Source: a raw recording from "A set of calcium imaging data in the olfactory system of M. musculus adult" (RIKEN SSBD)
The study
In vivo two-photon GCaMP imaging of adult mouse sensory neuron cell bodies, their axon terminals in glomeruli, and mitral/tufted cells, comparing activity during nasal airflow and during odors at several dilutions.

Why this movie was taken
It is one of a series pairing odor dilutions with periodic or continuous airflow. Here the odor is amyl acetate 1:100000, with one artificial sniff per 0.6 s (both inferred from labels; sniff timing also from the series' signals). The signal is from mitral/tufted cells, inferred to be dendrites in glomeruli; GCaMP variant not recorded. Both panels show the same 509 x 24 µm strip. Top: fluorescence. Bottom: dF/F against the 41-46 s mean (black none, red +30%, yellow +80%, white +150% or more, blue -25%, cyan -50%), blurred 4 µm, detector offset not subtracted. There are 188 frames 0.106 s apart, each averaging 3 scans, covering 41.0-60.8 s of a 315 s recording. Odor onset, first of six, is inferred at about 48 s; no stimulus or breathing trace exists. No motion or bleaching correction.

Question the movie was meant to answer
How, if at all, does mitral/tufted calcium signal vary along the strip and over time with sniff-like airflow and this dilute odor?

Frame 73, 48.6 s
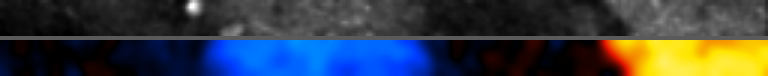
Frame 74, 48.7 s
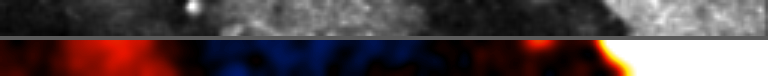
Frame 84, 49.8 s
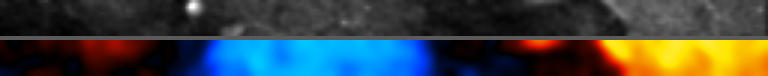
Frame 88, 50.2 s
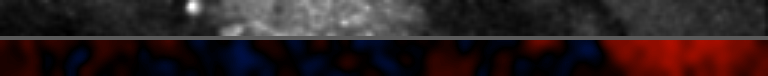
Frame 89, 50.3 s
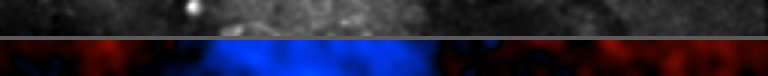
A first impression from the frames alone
A strongly sniff-driven territory loses two peaks while its neighbors respond to odor. Seen: GCaMP peaks reach only about -2% and -5% near 48.8 and 49.5 s, against +20-28% before odor, and the trough at 49.8 s deepens to about -43%. The compact border body stays steady, so this is not a general loss of light. A deeper trough as well as lost peaks suggests that some continuing drive was also removed. Inference: either interneurons recruited by active glomeruli inhibit these tufts, or their own sensory axons release less glutamate, for example because amyl acetate antagonizes the receptor or reduces its airflow response. The second would mean that odor can cancel an airflow signal before it reaches the bulb.

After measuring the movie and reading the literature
Odor briefly weakens a neighboring airflow-driven glomerulus
When a very dilute odor strongly excites two patches of smell-relay dendrites, the patch between them, which normally brightens with every artificial sniff, loses about a quarter of its light for two sniffs, and it dips again when the odor is given in a steady air stream.

What cannot be tested comes first. Only one odor presentation per airflow mode is supplied, with no blank-odor trial, no axon-terminal or glutamate recording of this glomerulus and no drugs. The cause is therefore open.

The observation itself is solid. In the mouse olfactory bulb, the middle territory of this strip brightens with every artificial sniff before odor. When dilute odor excites the territories on both sides, it dims: 2 of 2 odor-period peaks are low (0.97 and 0.92 of baseline), and 0 of 30 odor-free peaks are (1.31 +/- 0.03, minimum 1.245), in 20 of 20 sub-blocks. Gamma, offset, three-scan averaging, motion and saturation do not produce it.

The reader's wording needs two changes. The peaks are reduced, not lost: each keeps its timing and a little over half its rise. And the deeper trough does not show that continuing drive was removed, because calcium carried over from smaller peaks predicts most or all of it.

The companion movie, 1 of 1, supports loss of ongoing drive more directly. Under continuous airflow the sniff rhythm is absent (amplitude 0.008 against 0.357), yet the same territory dips 24% twice at the odor. None of 468 odor-free frame pairs dips as deeply. The evidence lies in the depth: correlation with the neighbors barely beats shifted controls, and a lone odor-free dip reaches 17%. Two odor pulses still arrived in this movie, so an effect of the valve on airflow is unlikely but not excluded.

I favor inhibition recruited in the bulb by active glomeruli (about 55%), with odor inhibition of this glomerulus's own sensory neurons next (about 30%). Published suppression of mitral/tufted tufts survives presynaptic GABA-B block and is abolished by ionotropic glutamate block (PMC8578712), which leans towards circuitry. Against this, suppressed tufts usually receive less glutamate (PMC8059884), and the second peak here is as reduced as the first although the left territory's second response is only a third as large. Nothing measured here separates the two causes.

As biology this is familiar. Suppressed glomeruli beside excited ones are well described; in one study 14% of 915 were purely suppressed, more strongly when the field was more excited (PMC11908152). The nearest paper opened is PMC8578712. What is left is one glomerulus seen losing part of its airflow-driven signal under pulsed air and dipping under steady air. The likely source, Iwata et al. 2017, could not be read and may plot exactly this.

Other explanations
1) Odor inhibits this glomerulus's own sensory neurons (antagonist or inverse agonist): about 30%. Untested. For: reduced glutamate in suppressed tufts, with receptor-level inhibition listed among causes. Against: nothing here directly; timing fits equally well.
2) GABA-B presynaptic inhibition of sensory terminals: about 7%. Against: M/T suppression persisted with CGP35348.
3) Odor delivery changes the airflow: about 7%. Untested without a blank trial. For: two dips 0.63 s apart under 'continuous' flow show that odor still arrived in pulses, so a valve-linked flow change is possible there too. Against: in the periodic movie the sniff rhythm kept its timing, and odor reached neighbors strongly on the same sniffs.
4) Motion, focus, bleaching, saturation, gamma, offset or frame averaging: under 1%.

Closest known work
NEAREST: PMC8578712 (opened, passages and long section). Same: two-photon GCaMP6f in M/T tufts of anesthetized mice under artificial inhalation; odor lowers fluorescence in some glomeruli while others are excited; it also tests cause with drugs. Different: the passages read do not show one glomerulus losing clean-air sniff peaks, nor pulsed against continuous airflow. That pairing is all that is left as new here.
PMC8059884 (opened, passages): suppressed M/T calcium nearly always with lower glutamate. No airflow-mode comparison seen.
PMC11908152 (opened): 14% of 915 categorized M/T glomeruli purely suppressed; suppression scales with excitation in the field. Awake, higher concentrations.
PMC6597857 (opened, passages): artificial inhalation; suppression in 9% of mitral and 2% of superficial tufted cell-odor responses.
PMC7335155 (opened, passages): antagonism between odors in sensory neurons, not tested on airflow.
PMC13116878 (opened): ongoing, partly airflow-driven glomerular activity permits graded decreases.
PMC3610170, PMC7378796 (opened, passages): sniff-locked M/T imaging, less close.
Not readable: Economo 2016 (PMC6474342), Inagaki 2020, Iwata 2017; any of these could already show it.

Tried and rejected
- Deep trough as proof of lost steady drive: carry-over from smaller peaks accounts for most or all of it, depending on the floor.
- Lag of dip behind excitation as a test of mechanism: frames are 0.106 s apart and indicator decay delays a fall. Best correlation at zero lag.
- Correlation with neighbors as evidence: barely beyond shifted controls. Regression slopes do exceed the controls (-0.25 against -0.13 right; -0.40 against -0.22 left).
- 11-frame mean: strong in the periodic movie (0.714 against 0.934-1.013), weak in the continuous one (0.883 against a minimum of 0.920), since it averages over recovery.
- An odor-free dip to -17% occurs at frame 167 of the continuous movie, so single dips of moderate size are not special.
- Deconvolution of the periodic movie: drive about 0.6 of normal, but 31% of estimates negative at 0.4 s decay.
- Border body as an odor-excited interneuron: small rise mixed with spill-over from the left territory.

